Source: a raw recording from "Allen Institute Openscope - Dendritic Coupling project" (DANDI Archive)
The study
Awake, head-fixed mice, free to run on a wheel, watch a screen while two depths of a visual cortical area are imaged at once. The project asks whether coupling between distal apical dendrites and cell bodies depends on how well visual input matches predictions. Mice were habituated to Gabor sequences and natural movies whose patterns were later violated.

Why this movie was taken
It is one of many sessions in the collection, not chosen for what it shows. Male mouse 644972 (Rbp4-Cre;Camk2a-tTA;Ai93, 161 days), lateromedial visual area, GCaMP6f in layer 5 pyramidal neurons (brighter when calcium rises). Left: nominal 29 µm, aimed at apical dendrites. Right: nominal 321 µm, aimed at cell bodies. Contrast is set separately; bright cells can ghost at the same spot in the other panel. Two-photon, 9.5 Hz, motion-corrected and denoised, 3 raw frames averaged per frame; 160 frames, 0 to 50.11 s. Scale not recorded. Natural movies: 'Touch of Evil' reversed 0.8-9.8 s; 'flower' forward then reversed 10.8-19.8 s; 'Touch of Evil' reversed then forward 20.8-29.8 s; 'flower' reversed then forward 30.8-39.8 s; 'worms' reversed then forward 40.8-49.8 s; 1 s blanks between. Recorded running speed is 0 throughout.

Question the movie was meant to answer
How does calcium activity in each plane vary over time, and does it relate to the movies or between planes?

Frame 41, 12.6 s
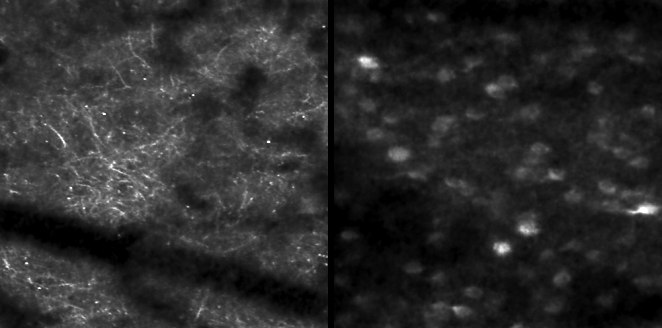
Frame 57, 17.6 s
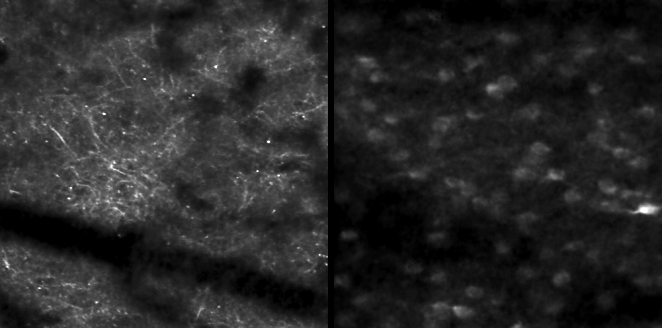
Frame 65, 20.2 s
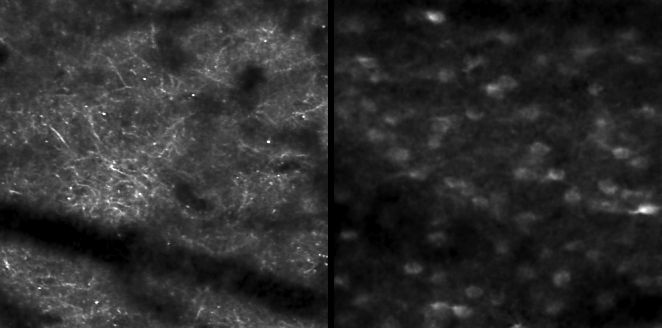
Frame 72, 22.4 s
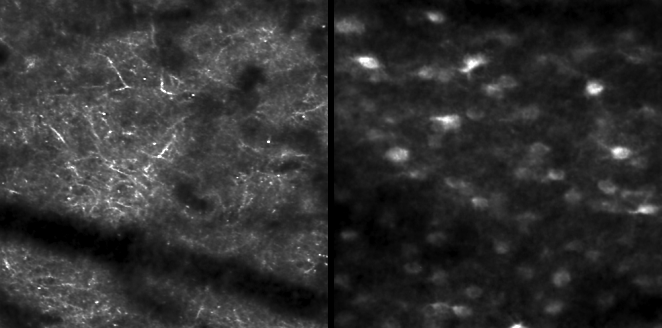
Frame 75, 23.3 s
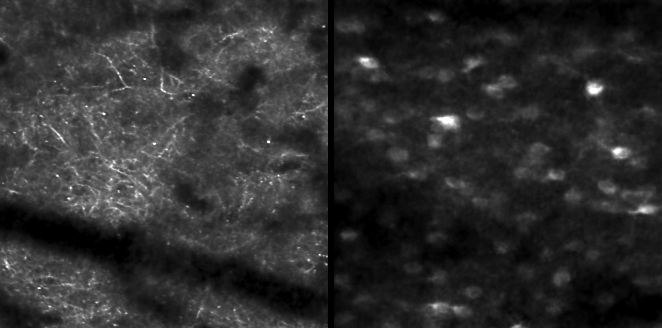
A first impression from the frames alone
Putative tufts sit at nearly the same sideways offset from their somata, suggesting tilted apical trunks and a rule for matching branches to cells. Frames, judged by eye: the notes' two soma-branch pairs share a displacement. The distant soma and the long branches across the vessel, and the 22-26 s soma and its two branches, both have the branches shifted left by roughly 0.35-0.45 of a panel width with little vertical shift. Two further co-timed pairs fit. The diagonal branch lit at 22.4-22.7 s matches the strongly active soma near the right side at the same height. The branched segment near the top at 39.4 s matches the far-off late-joining soma near the upper right. The dense patch at 38.8 s lies where the central surging soma's tuft would be predicted. Ghosts appear at the same spot in both panels, so a large fixed offset is not ghosting. Established: apical dendrites in one patch of cortex run roughly parallel, so an optical axis tilted to the column displaces their tufts in a common direction. Inference: several unassigned branches may be assignable, and the pairing gains structural support beyond correlation. Caveats: the pairs were picked by eye from many active cells, the first branch set is wide, and the two panels may be registered differently.

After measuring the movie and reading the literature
Some dendrite tufts lie sideways from their cells
In one mouse, a minority of deep cell bodies (6 of 35 testable, about four times chance) had their strongest co-active superficial dendrites about 0.4 of a picture width to the left, and the same shift showed on three consecutive days, though its cause is untested.

The decisive test of mechanism, tracing trunks in a z-stack, cannot be run here. What follows is about co-activity and position only, in one mouse.

The first reader proposed, by eye, that superficial branches lie a fixed distance to the left of the deep cell bodies they fire with. I correlated every deep soma with every active patch of the dendritic plane and plotted where the correlated patches lie. Two clusters stand out: zero displacement, the expected ghosting, and 128 px to the left, 0.39 of a panel width. Shuffling soma positions while keeping all timing did not reproduce it. Averaging and my own filtering are not the cause: the peak stays with no smoothing, no global or baseline subtraction, and onsets alone.

The rule holds for a minority. Six of 35 testable somata have their densest coupled dendrites at that displacement, against 1.5 by shuffle; on the next and previous day it is 6 of 34 and 4 of 21. With the main movie left out, the two other days pooled again peak 136 px to the left, although neither gives a robust peak alone. Removing the six strongest somata takes the main result below significance.

Four of the reader's six branch sets have, as their best match, a soma 95-147 px to the right, and so does one further set. The 22.4 s diagonal and the 38.8 s patch lie where the rule predicts but fire amid many cells and correlate better with others. Overall the best-correlated soma was within 40 px of the prediction in 4 of 9 sets, so this is a hint for matching, not a rule.

In three other mice the displacement is absent: 1 of 41, 0 of 15 and 0 of 2 somata. Only the first is informative.

The likeliest explanation is that some somata and their own tufts are both in view and that trunks slope relative to the line joining the planes. Neither part is shown. Recurrence of the same pairs next day is higher in the window, but within single somata only 9 of 12 agree (p 0.09). A lateral offset between the beams would look the same. Somata are stretched along the axis, but also in mice without the peak, and their footprints are not lopsided.

The nearest paper I opened, PMC6974354, matched L5 somata and tufts by tracing sparsely labelled neurons and found strong coupling. What is left as new is the untraced displacement map in dense label. I found no publication of this dataset. The result is real in this mouse, useful to its analysts, and probably ordinary geometry.

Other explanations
1. Fixed beam or panel-registration offset with upright trunks. For: would also be stable across days. Zero-offset ghosts do not exclude it, because leaked light is placed by scan time (inference). Against, weakly: one informative other mouse lacks the displacement (1 of 41 somata), but its settings may differ. About 0.3, possibly combined with slant.
2. Different neurons of a co-active ensemble, spatially arranged. For: bursts at 22.4 and 38.8 s give several equally correlated non-displaced somata; (+128,0) excess in frames 66-95 and on day 162; weak within-soma recurrence. Against: one compact peak when days are pooled, survives burst removal. About 0.15 as main cause; it certainly contaminates single assignments.
3. Chance or by-eye choice. Against: shuffles and held-out days. About 0.02; main-movie dependence on six somata noted.
4. Processing. Averaging three frames blurs order within 0.3 s and inflates coincidence, but does not create a direction, and shuffles keep it. The peak is unchanged (-120 to -128 px, p 0.007) without my smoothing, without global subtraction, without baseline removal, or with onsets only. Motion residual is 0.1 px or less. The authors' motion correction could shift a panel by a constant, which belongs to rival 1; denoising could not be undone, since only the processed movie is available. The excerpt is 50 s per day, so cells silent then are missed. Below 0.03.
5. Ghosting: separate, at zero. Below 0.01.

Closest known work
Nearest, opened (passages): PMC6974354, Francioni et al., L5 soma, trunk and tuft at two planes in sparsely labelled V1, identity fixed by z-stack tracing, highly correlated signals. Same: compartments of one L5 neuron matched across planes. Differs: sparse label, tracing, planes about 170 um apart; no population displacement map in the passages read. What is left as new: only the displacement map from densely labelled, untraced two-plane activity, in one mouse.
PMC10860604 (opened, passages) and PMC10192216 (opened, passages): predecessor data, single plane, compartments not matched; 400 um field on a different microscope.
PMC13537764 (opened, passages): frontal L5 tufts and somata in mostly alternating sessions; branches grouped into putative neurons by correlation, no soma matching by displacement in the passages read.
PMC5440592 (not opened, search text only): apical dendrites share a radial orientation. Roughly parallel apical trunks, displaced when viewed obliquely, are established knowledge.

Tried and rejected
Soma-footprint asymmetry as direct evidence for leaning trunks: null in the main movie; other mice give isolated nominal p values in opposite directions (0.004 and 0.03). A common displacement in other mice: not found, informative in one only. The rule as a stand-alone assigner: 3 of 9 (nearest) or 4 of 9 (within 40 px). Within-soma recurrence across days: 9 of 12, p 0.09, not significant. Soma elongation as proof of slant: rejected, shared by mice without the peak. Thinning blocks to 250 is not a proper power test for other mice, as it keeps every soma; replaced by thinning somata. First pooling script failed, redone.

